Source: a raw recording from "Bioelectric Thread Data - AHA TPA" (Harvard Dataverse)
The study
Bioelectric threads are fibrin threads seeded with human iPSC-derived cardiomyocytes (WTC-GCaMP6f line), meant to carry excitation between pieces of heart tissue. This dataset tests delivering them by suturing into a perfused, healthy rat heart. One heart received three sutures in turn, so trials are not independent.

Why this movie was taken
It is one of several suture 3 trials, unpaced or paced at different rates; another is also at 1.5 Hz. The view is the left ventricle. Left: raw fluorescence, grey (inferred green camera). Right: dF/F, 0-26.7%, square-root scale, black-purple-orange-pale yellow, against a 4 s running baseline, lightly smoothed and damped in dim areas. The channel mixes GCaMP6f calcium (human cells only) with weak di-4-ANEPPS voltage signal from the rat heart (1-2%, brightening on depolarisation). About 33 µm per pixel before 3x enlargement. Recorded triggers: 24 pulses, first at 0.57 s, then every 0.666 s; electrode site not recorded (probably the suture). 546 frames of 30 ms, averaged from 1 ms, span 0-16.38 s. Motion is uncorrected, so edge and texture flicker may be movement, and glow beside tissue scattered light. Use of a contraction blocker is not recorded.

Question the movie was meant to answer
Does fluorescence change in the sutured heart during 1.5 Hz stimulation, where, and with what timing relative to the pulses?

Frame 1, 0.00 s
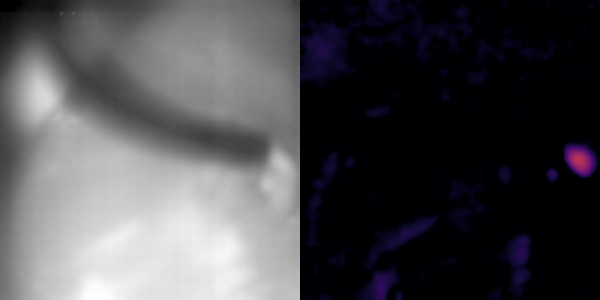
This is a perfused rat left ventricle carrying fibrin sutures seeded with human cardiomyocytes. In both cell types, an action potential opens calcium channels, and the entering calcium triggers release from the sarcoplasmic reticulum and contraction. Rat myocytes pass excitation to each other through gap junctions. The human cells could follow the rat heart, be driven directly by the pulses or beat on their own, because iPSC-derived cardiomyocytes are often spontaneously active. Only they carry GCaMP6f, so their calcium can brighten this channel far more than the rat voltage dye can. The experiment asks whether that brightening keeps step with 1.5 Hz pulses.

The first pulse is still 0.57 s away, yet a compact spot at the right end of the dark, curved band already stands roughly 6-7% above baseline. It overlaps a bright patch there, probably exposed suture material, although the band itself cannot be identified from this frame. That rise exceeds the 1-2% expected from rat voltage, so human cells may be in a spontaneous calcium transient. A bright edge shifted by a heartbeat could look the same. The surrounding myocardium shows only faint, scattered change, with no recognisable activation wave. One frame cannot tell whether the spot is rising, falling or repeating.

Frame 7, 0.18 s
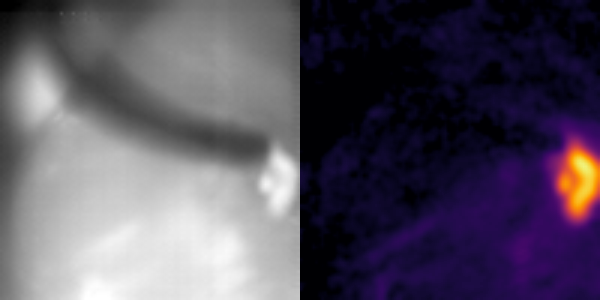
The human cardiomyocytes in the exposed suture patch are going through a calcium transient, with about 0.4 s still to go before the first pulse, so that pulse cannot have caused it. Calcium rises first in the upper part of the patch, reaches the lower lobe by about 0.06 s and the inner edge by 0.12-0.15 s. It climbs past 20% while the patch brightens in place, which weakens my earlier motion explanation. The sequence suggests cell-to-cell spread at just under 1 cm/s along the arc, slower than the roughly 4-24 cm/s reported for human cardiomyocytes cultured on fibrin microthreads [PMC6004416], though staggered local firing could look similar. The rise is slowing by 0.18 s; such gradual upstrokes are typical of iPSC-derived cardiomyocytes.

At 0.18 s the ventricle below the dark band brightens by about 1% within one frame. The nearly equally bright patch cast no such wide glow at 0.15 s, so this is probably rat depolarisation, perhaps an intrinsic beat. It follows the start of the human transient, so it did not trigger it; whether the two are coupled is unknown.

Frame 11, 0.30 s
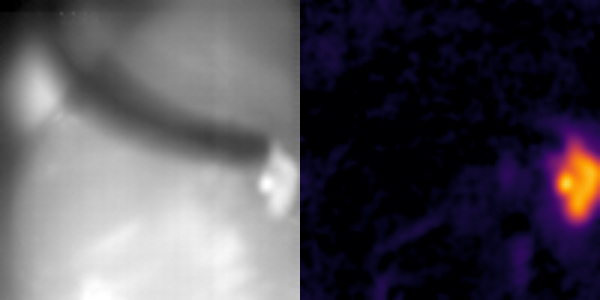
The rat ventricle completes a brief electrical response while the human cells stay loaded with calcium. The faint rise below the dark band, strongest toward the suture side at 0.18 s, reaches the far left myocardium by 0.21 s. It is fading by 0.24 s, lingers longest on that left side, and is mostly gone by 0.30 s. This order and the duration of under about 0.1 s fit a rat action potential sweeping away from the suture side and repolarising, and strengthen the voltage reading. Thin streaks that remain along bright tissue texture are more likely contraction shifting edges.

In the suture patch, the main arc peaks around 0.18-0.21 s and slips to roughly 18%, while the inner lobe keeps brightening and now exceeds it, so the lobe's cells peak later. The arc's slow decline probably reflects SERCA and sodium-calcium exchange clearing calcium, smoothed by GCaMP6f's own slow unbinding. The first pulse is still 0.27 s away, so both events remain unstimulated by the recorded train.

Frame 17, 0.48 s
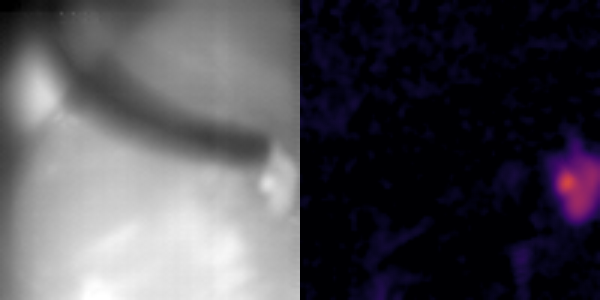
The human cardiomyocytes in the suture patch are now clearing their calcium. The main arc falls from roughly 17% to 4% above baseline, halving by about 0.4 s, and drops faster than it did just after its peak. The inner lobe falls from about 20% to 7-9% and stays brighter than the arc, consistent with its later peak. The patch empties in the order it filled, upper part first, then the lower arc, then the lobe, over less than 0.1 s. That fits each cell removing its own calcium at a similar rate after a staggered start, probably through SERCA and sodium-calcium exchange.

The rat ventricle shows no second depolarisation. Faint patches near the suture weaken gradually or persist, which fits scattered light or residual motion better than another beat.

At 0.48 s the human cells are only partly recovered, with the first recorded pulse 0.09 s away. I should qualify the spontaneous reading: if pacing was already running before the recording, a pulse would have fallen near -0.1 s and could have started this transient. The timing of the next rise will help separate these possibilities.

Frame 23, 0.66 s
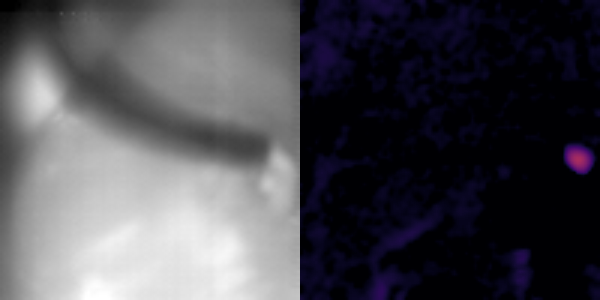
The human cardiomyocytes finish one calcium transient and begin another soon after the first pulse at 0.57 s. The main arc empties first and the later-peaking inner lobe last. A small new rise then appears in the upper patch at 0.63 s and reaches roughly 5% by 0.66 s, much as at 0.00 s. Two matching rises about 0.66 s apart fit the pulse interval and weaken my earlier "spontaneous" reading, though a free-running rhythm of similar rate remains possible. Onset could precede 0.63 s, because signal below the running baseline shows as black.

The rat ventricle depolarises again at 0.51 s, before the pulse. The faint rise starts across the myocardium below the band and toward the suture, covers the far left by 0.54 s, and is nearly gone by 0.60 s. It comes about 0.33 s after the last, near 3 Hz, so the rat is probably beating intrinsically. Human calcium kept falling through it, arguing against 1:1 coupling; the human cells could still answer every second rat beat after a delay.

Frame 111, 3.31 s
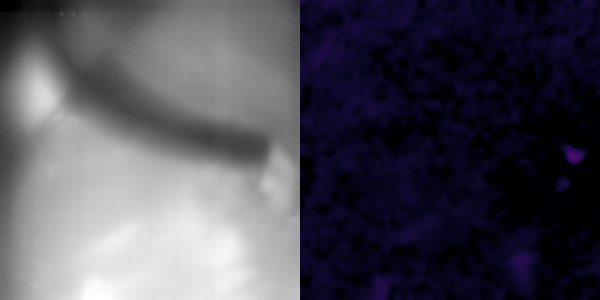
The human cardiomyocytes in the suture patch have settled into a repeating transient that keeps step with the pulses. The upper patch is again just beginning to rise at 3.31 s, about 0.08 s after the pulse due near 3.23 s, much as at 2.64 s and 0.66 s. Between these, the arc fills first, while the inner lobe is still at baseline at 2.74 s. The lobe overtakes it by 2.98 s and empties last, still visible at 3.22 s. This preserved order suggests a fixed activation path, and the similar peak, just over 20%, shows no obvious calcium fatigue. The delay from pulse to rise varies by only a few milliseconds over these cycles.

The rat ventricle depolarises at about 2.86 and 3.22 s, keeping its faster rhythm. The second wide brightening comes while the patch is dim, so scattered light cannot explain it. Rat beats still fall about 0.3 and 0.6 s after each pulse, as at the start. Two rat cycles last almost exactly one pulse interval, so phase alone cannot yet separate pulse capture of the human cells from 2:1 following of the rat.

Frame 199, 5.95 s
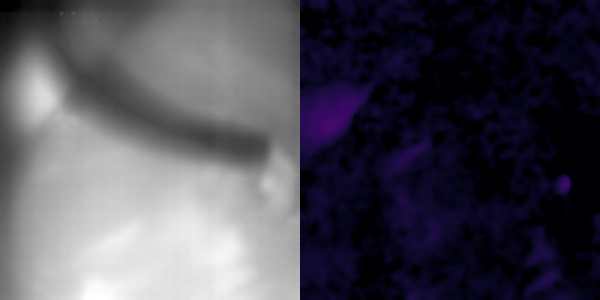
The human cardiomyocytes still run one calcium transient per pulse, with no dropped beat or fatigue visible in this cycle. The upper patch is quiet 0.06 s after the pulse due at 5.23 s, but strongly bright at 5.38 s. The arc peaks above 20% at 5.47-5.53 s. The inner lobe lags, overtakes the arc by 5.62 s and still holds a trace at 5.95 s, so activation and clearance keep their order.

The rat ventricle depolarises around 5.53 and 5.88 s, still about twice per pulse. Rat and human rhythms stay aligned within sampling error, by coupling, shared drive or coincidence.

Bright tissue at the opposite end of the band gains about 1% and keeps it through 5.95 s, without a pulse-locked transient. This is probably slow tissue displacement, not calcium release.

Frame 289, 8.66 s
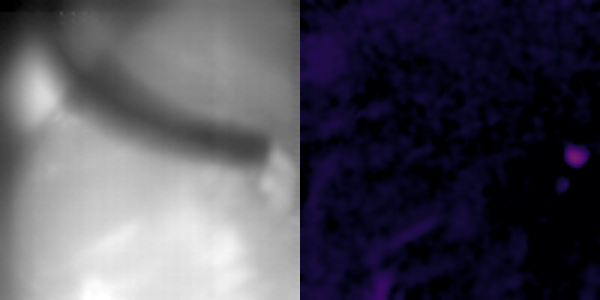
The human cardiomyocytes are still following the 1.5 Hz train, starting a new calcium transient in the upper patch at 8.66 s, about 0.10 s after the pulse due near 8.56 s. The same spot is similarly bright at 7.99 s and looked alike at 0.66 s, twelve pulse intervals ago. Staying within about a frame over twelve cycles would require a free-running rhythm to match the train to within about 0.5%, so pulse drive, directly or through the rat heart, is now more likely than coincidence.

The arc still peaks above 20%, without visible fatigue. The inner lobe still holds a trace of calcium at 7.99 s, empties by 8.08 s while the arc is already bright, then refills by 8.17 s and outshines the arc by 8.33 s. Its cells therefore activate late as well as clearing late, probably because conduction to them is slow.

The rat ventricle brightens around 8.20 and 8.53 s, still about twice per pulse and close to its opening phase. The slow gain at the opposite end of the band collapses near 7.1 s within a few tenths of a second, with no calcium-like time course, which supports tissue displacement.

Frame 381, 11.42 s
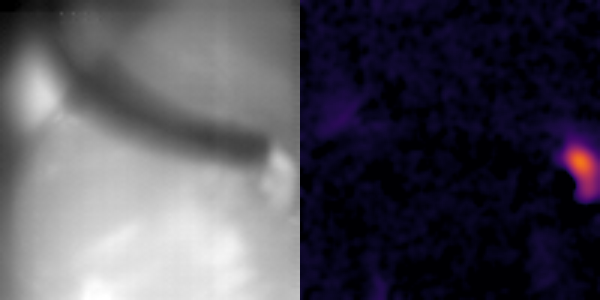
The human cardiomyocytes still run one full calcium transient per pulse, with no visible fatigue. The arc is bright 0.20 s after the pulse due near 10.56 s, peaks above 20% around 10.85 s and empties by 11.33 s, with the inner lobe again filling and clearing late. By 11.42 s, about 0.19 s after the next pulse, the arc is refilling from above while the lobe stays dark.

The human response is now starting later. Its steepest rise, steady at about 0.12 s after the pulse for most of the train, slips over the last few pulses and comes about 0.17 s after the one at 11.23 s. The upper patch is still quiet 0.10 s after that pulse. The delay from upper patch to lobe hardly changes, so the added time probably arises between the stimulus and the first cells seen here, as slower conduction or weaker capture upstream.

The rat ventricle depolarises at about 10.85 and 11.18 s. The first brightening is gone by 10.94 s although the patch stays bright, so it is not scattered light. Rat beats do not shift later with the human response, which argues against the human cells following every second rat beat.

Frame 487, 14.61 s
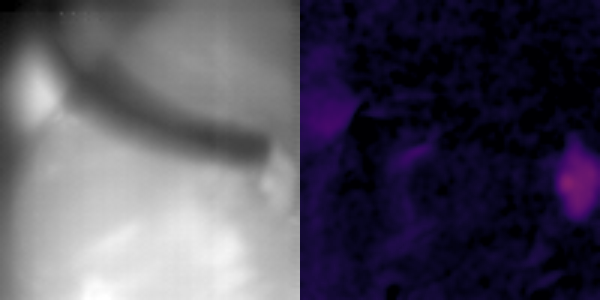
The human cardiomyocytes miss one pulse and then resume along the same path. They answer the pulses at 11.89 and 12.56 s, and the late onset seen at 11.42 s shortens by about 0.03 s. They then give no transient to the pulse due at 13.22 s, although the rat depolarises three times in the gap, so rat beats alone do not start human transients. Without that transient, patch fluorescence keeps falling well below its usual trough. At 1.5 Hz the cells, or GCaMP6f itself, had therefore not fully returned to rest between pulses.

The pulse due near 13.89 s is answered early, with the steepest rise about 0.11 s after it, and the inner lobe follows with a shorter delay than before. Rest has probably restored excitability and conduction. The arc appears to peak near 25% and 2-3% remains at 14.61 s, but both are inflated because the pause lowers the running baseline. The raw peak is no higher than before; only its starting level is lower.

The rat ventricle depolarises at 14.16 and 14.49 s, keeping its 0.33 s rhythm and its phase against the pulses to within about 0.03 s. The human restart two pulse intervals after the last response fits the pulses.

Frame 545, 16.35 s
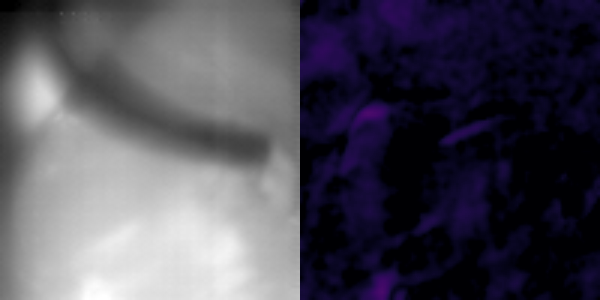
The human cardiomyocytes fail to answer the final pulse, due near 15.89 s. They answer those at 14.56 and 15.22 s, but progressively later: after the pause the steepest rise comes about 0.11, 0.12 and then 0.14 s after the pulse, and the inner lobe's rise is delayed even more. Lengthening delay followed by a dropped response resembles Wenckebach block. The last transient has an ordinary size and duration in raw fluorescence; its apparent height, and the roughly 11% remaining at 15.87 s, are exaggerated by the lowered running baseline. Calcium then drains steadily, lobe last, and the patch is at baseline by 16.35 s, when a normal response would be just past its peak.

Simple refractoriness is a weak explanation, since about 0.5 s had passed since the last activation and the patch answered after a similar interval near 12 s. Capture or conduction may instead be marginal upstream of the visible cells.

The rat ventricle keeps its rhythm, depolarising around 15.84 and 16.17 s with similar strength. Neither beat evokes a human transient. The result is timed human responses to most pulses, with intermittent loss of capture.

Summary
Human cardiomyocytes at the exposed suture patch repeatedly release and clear calcium in a perfused rat ventricle. GCaMP6f reports each transient. Calcium rises first in the upper patch, spreads down the arc in under 0.1 s (just under 1 cm/s) and reaches the inner lobe about 0.1 s late; the patch also clears in that order. There are 23 transients: 20 regular ones, about 0.66 s apart, peaking from 0.2 to 12.9 s, then three at about 14.2, 14.9 and 15.6 s. The first precedes the first recorded pulse, but it falls where a pulse at -0.1 s would place it, so pacing was probably already running.

No transient answers the pulses at 13.22 and 15.89 s. During the first gap, patch fluorescence falls well below its usual trough, so recovery between 1.5 Hz pulses was incomplete.

The rat myocardium separately brightens by about 1% every 0.33 s throughout (3.0 Hz), almost simultaneously across the view and slightly later far from the suture. This is probably the rat action potential.

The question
Yes. Human calcium at the suture patch rises by 20-25%, with much weaker, probably electrical, change across the rat ventricle. For most of the train the upper patch begins to rise about 0.1 s after each pulse, climbs most steeply at about 0.12 s and peaks near 0.29 s; the lobe peaks near 0.38 s. Of 24 pulses, 22 are answered.

The evidence favours pulse drive. In the second 1.5 Hz trial, human latency is the same although rat beats are shifted by about 0.1 s against the pulses. At 2 Hz, human transients still start 0.1-0.2 s after a pulse, with dropped responses, while the rat stays near 3 Hz at varying phase. The rat is therefore probably beating intrinsically, its alignment here arising because two of its cycles nearly equal one pulse interval. Nothing shows excitation passing between the human cells and the rat. The electrode site, and so the route from pulse to patch, remains unknown.

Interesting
1. Human responses lengthen before failing, as in Wenckebach block, though not every time. Steepest-rise delays after the pause run about 0.11, 0.12 and 0.14 s, then the second miss. Before the first miss they lengthen from 0.12 to 0.17 s by 11.4 s but shorten to 0.15 and 0.14 s on the last two beats. At 2 Hz, delay often lengthens before a drop. Confidence is moderate for the second miss and low for the first. The original 1 ms recordings, graded rates and stimulus strengths would separate conduction block from marginal capture.

2. Conduction in the patch is slow, compared with about 4-24 cm/s reported for human cardiomyocytes on fibrin microthreads [PMC6004416], and the lobe is reached last in every transient. Its cells may be weakly coupled or on a longer path. I am confident of the order, less of the cause. Voltage mapping at higher magnification and connexin-43 staining could distinguish these.

3. The transients around the pause look larger mainly because the running baseline spans it. In raw fluorescence their peaks are no higher; only the first after the pause has a larger swing, by about a tenth, because it starts lower. This suggests that diastolic calcium, or slow GCaMP6f unbinding, accumulates at 1.5 Hz. Fixed-baseline analysis and deliberate pauses with a faster indicator would test it.

